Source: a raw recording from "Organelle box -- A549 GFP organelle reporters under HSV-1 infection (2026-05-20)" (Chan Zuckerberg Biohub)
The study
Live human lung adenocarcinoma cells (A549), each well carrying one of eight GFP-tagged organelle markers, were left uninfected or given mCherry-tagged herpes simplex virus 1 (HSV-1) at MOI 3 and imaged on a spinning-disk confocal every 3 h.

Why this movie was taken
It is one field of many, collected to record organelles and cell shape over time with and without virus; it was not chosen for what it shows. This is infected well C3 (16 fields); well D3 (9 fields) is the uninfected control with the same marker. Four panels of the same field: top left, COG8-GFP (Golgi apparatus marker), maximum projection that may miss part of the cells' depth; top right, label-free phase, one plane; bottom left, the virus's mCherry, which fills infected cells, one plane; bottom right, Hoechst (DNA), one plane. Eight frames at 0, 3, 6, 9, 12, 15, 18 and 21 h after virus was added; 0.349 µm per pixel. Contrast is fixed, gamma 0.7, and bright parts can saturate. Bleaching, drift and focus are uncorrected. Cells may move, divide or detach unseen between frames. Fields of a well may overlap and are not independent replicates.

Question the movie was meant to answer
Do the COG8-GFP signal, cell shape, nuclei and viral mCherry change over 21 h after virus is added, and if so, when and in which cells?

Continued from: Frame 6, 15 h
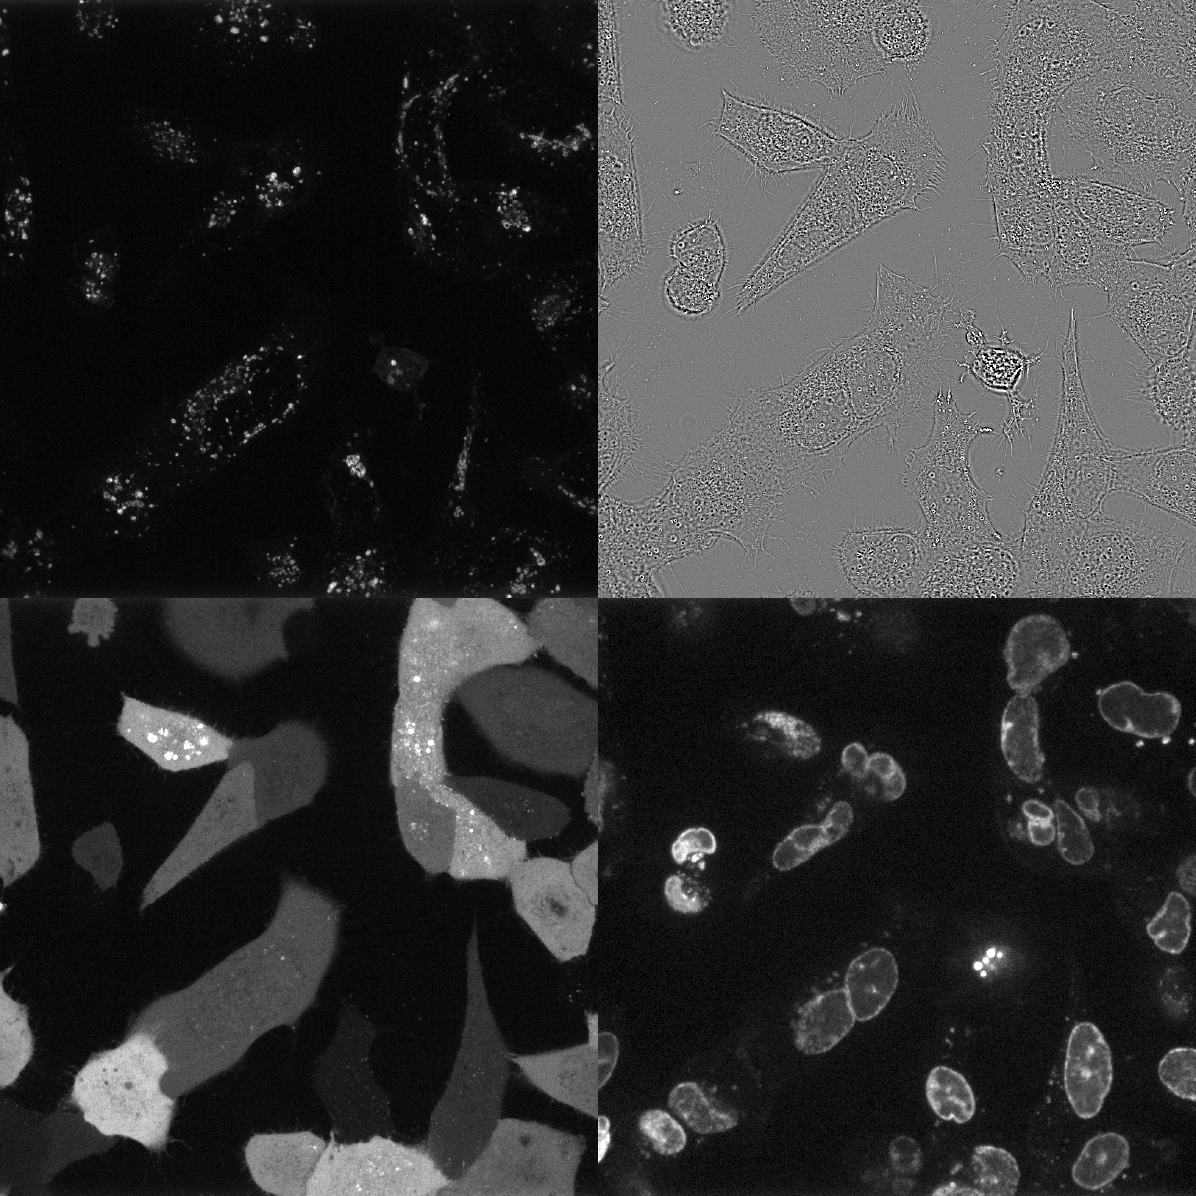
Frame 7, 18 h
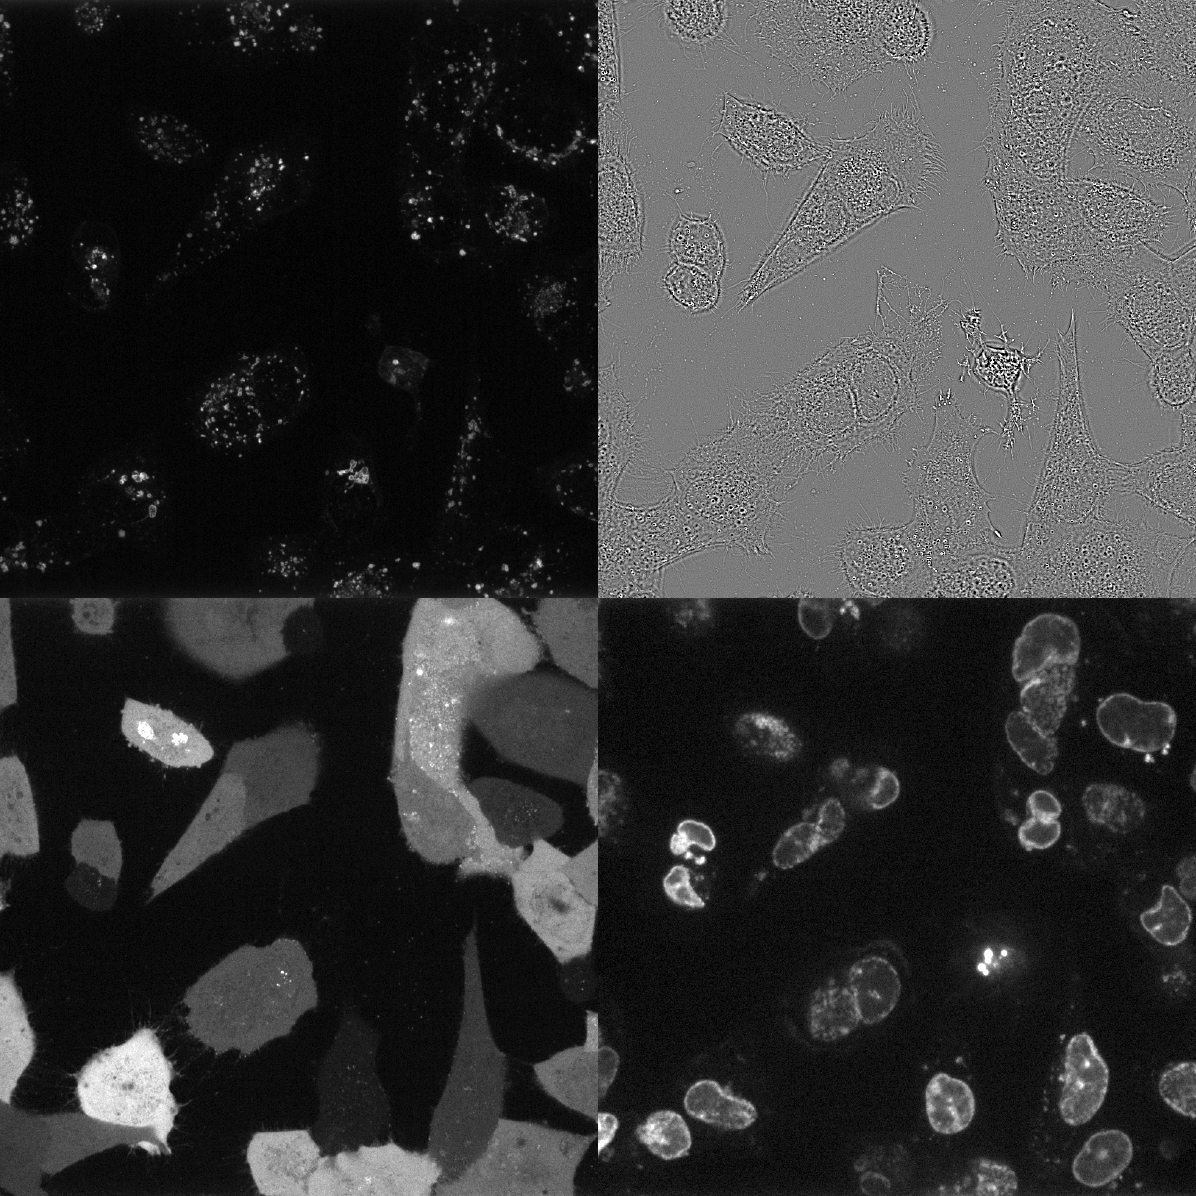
Infected cells are now drawing their contents together. The two-nucleus domain's mCherry has shortened from about 90 to 50 µm, into an oval, and parted from its very bright neighbour, which keeps nearly the same area and trails fine mCherry-filled fibres. Phase still shows thin lamella beyond the oval, so this is partial withdrawal rather than detachment; a higher focal plane could exaggerate it. Virus-altered actomyosin tension or adhesion probably drives it.

The brightest domain's three nuclei now lie pressed together in its upper part. The nucleus that sat in the lower limb at 15 h has left that limb, apparently moving some 40 µm through shared cytoplasm of nearly even mCherry, which strengthens the case for a syncytium. Its COG8-GFP rows have become scattered spots, so that alignment was transient. The bright spindle cell's fragments now extend along its process, while the two-nucleus domain's spots have drawn in around its nuclei. The dim cell below the gap still keeps a compact network.

The left pair's dark member is now dimly mCherry-positive, its chromatin already a crescent, and the rounded cell beside the broad upper cell is faintly positive too. In the small angular cell, mCherry bodies have gathered into two large clusters, suggesting coalescence or crowding as it contracts. Sharp mCherry steps persist elsewhere.

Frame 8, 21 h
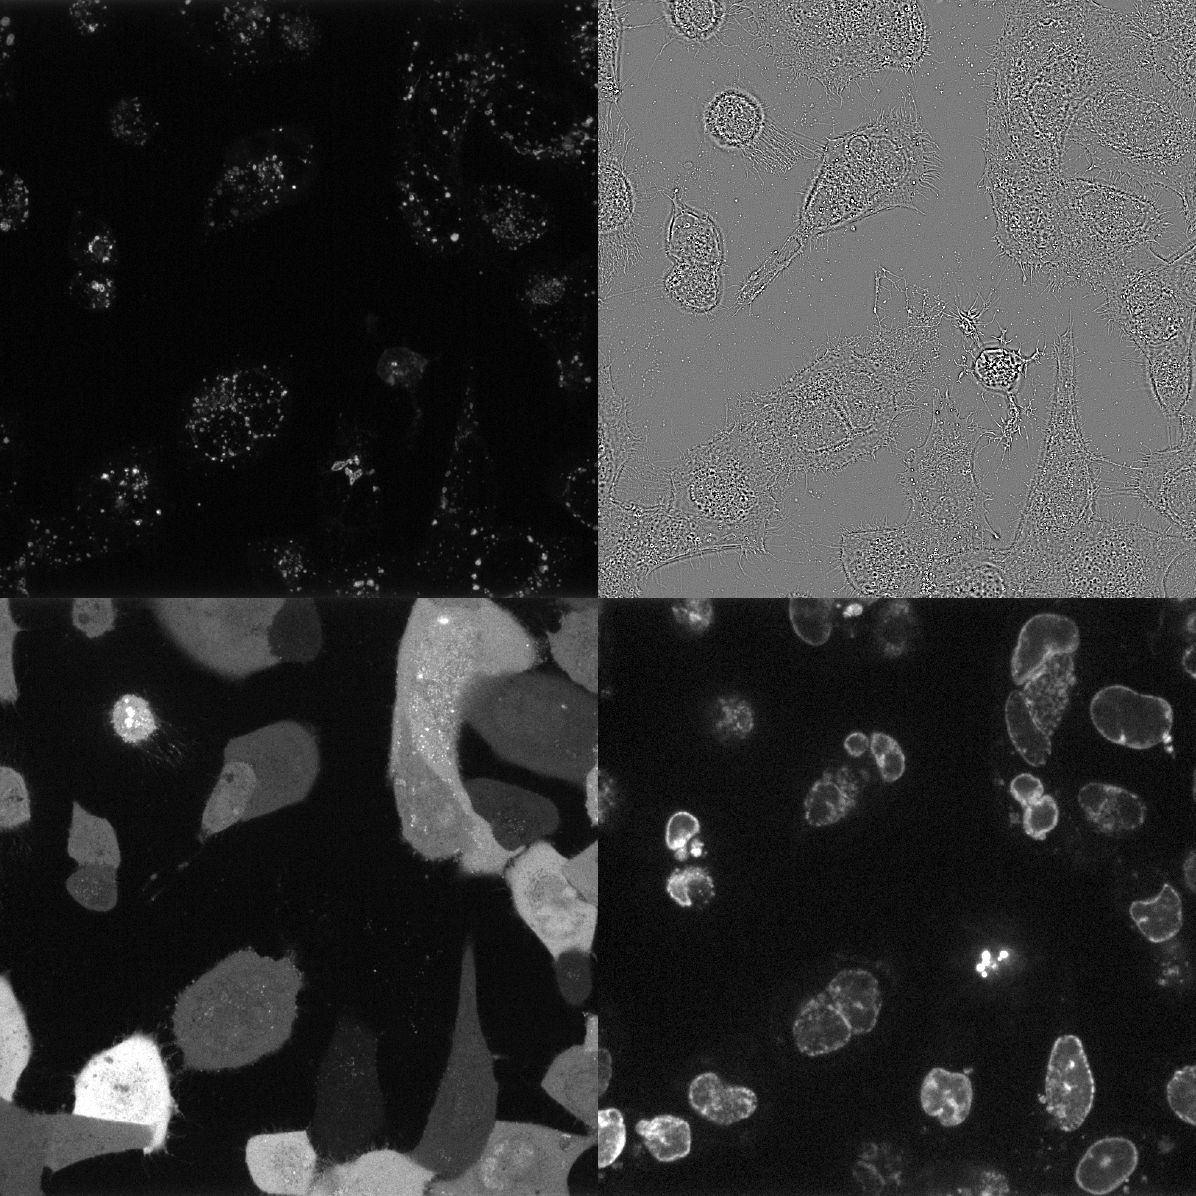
Contraction now goes furthest in the small angular cell, which has rounded up to less than half its 18 h area and left mCherry-filled retraction fibres toward the neighbouring spindle pair. Its two mCherry clusters have been crowded together and its Golgi spots confined to the small body. Its DNA stays dim and patchy rather than condensed into globules, so this looks like loss of spreading rather than the earlier apoptosis-like death. Recovery remains possible, since this same cell respread after contracting at 9 h.

The brighter spindle cell of that pair has pulled its cytoplasm and COG8-GFP fragments out of its long process, leaving a thin tail with a few mCherry remnants. Its sharp mCherry boundary with its partner persists, so they have not fused. The brightest domain's three nuclei stay pressed together.

In the left pair's late-starting member, mCherry keeps rising. The dim cell below the gap now has coarser chromatin partitions yet retains a networked Golgi, strengthening the case that nuclear remodelling precedes dispersal. Uninfected cells have by now closed their gaps, nearly doubled in number and kept compact, bright Golgi, whereas infected cells have not multiplied and hold about half their starting COG8-GFP. The failure to fill space and the Golgi loss therefore go with infection, with one well of each to compare.

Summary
COG8 helps tether vesicles recycling within the Golgi, and at 0 h COG8-GFP marks compact clusters or ribbons beside most nuclei in a flat, spread sheet. By 3 h, cells along the gaps had pulled in their lamellae, before any mCherry was visible. At 6 h, viral mCherry appeared in a few cells, some Golgi had become tubular or scattered, one nucleus had marginated chromatin, an mCherry-dark cell was dying, and three cells had probably fused. By 9 h most cells were positive. By 12 h chromatin was widely pressed into rims and partitions around dark chambers, as expanding HSV-1 replication compartments do in other work (PMC6832731), and COG8-GFP was mostly in spots and rings. The last dark cells in view, in the left pair and beside the broad upper cell, turned on at 15–18 h. From 18 to 21 h several infected cells contracted, a few others having rounded earlier, while Golgi fragments scattered or crowded around nuclei. In other HSV-1 infections the Golgi fragments at the late stage, as the microtubule-organizing centre is lost (PMC7948757), which could explain the dispersal.

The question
Yes: all four readouts change in this infected field, and two fields of the uninfected well do not show these changes. mCherry is absent at 0 and 3 h, appears in a few cells at 6 h, and spreads and mostly strengthens through 21 h at very different levels between cells. Golgi dispersal is visible in some cells at 6 h and common at 9–12 h, mainly in mCherry-positive cells, but a dim cell below the gap keeps a network to 21 h. Total COG8-GFP falls by about a third by 6 h and half by 21 h; uninfected cells keep theirs, so bleaching is an unlikely cause, and host shutoff or loss from Golgi membranes could contribute. Chromatin margination starts at 6 h and is widespread by 12 h. Retraction begins at 3 h and gaps widen to 9 h, whereas uninfected cells close theirs. Uninfected nuclei nearly double in number, with mitotic figures; the infected field shows no net increase and no mitotic figure. Order is known only to 3 h, one well of each leaves well effects open, and the mCherry-dark cell's death cannot be assigned to virus.

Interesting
1. Nuclear takeover may be separable from Golgi breakdown. The dim cell below the gap had marginated chromatin by 12 h yet kept networked COG8-GFP at 21 h. Dispersal may need late viral products or higher expression. Confidence is moderate, from few cells. Staining for ICP8 and late glycoproteins, with and without a viral DNA polymerase inhibitor, would test this.

2. Fusion seems local but early. Three cells, each with its own Golgi at 3 h, shared mCherry and one Golgi network at 6 h, and their nuclei had gathered by 18 h. Two cells beside the central gap followed at 9 h, while sharp mCherry steps persisted between many other neighbours. Fusion is likely but was not seen directly. Membrane labelling, dye transfer and faster imaging, with gB blocked, would test it.

3. The Golgi may tubulate before fragmenting: the brightest domain's network at 6 h became spots at 9 h. Confidence is low, because that network may be three merged Golgi and some mCherry-dark cells also had networks. Imaging every few minutes with cis- and trans-Golgi markers and labelled microtubules would show whether tubules become fragments.

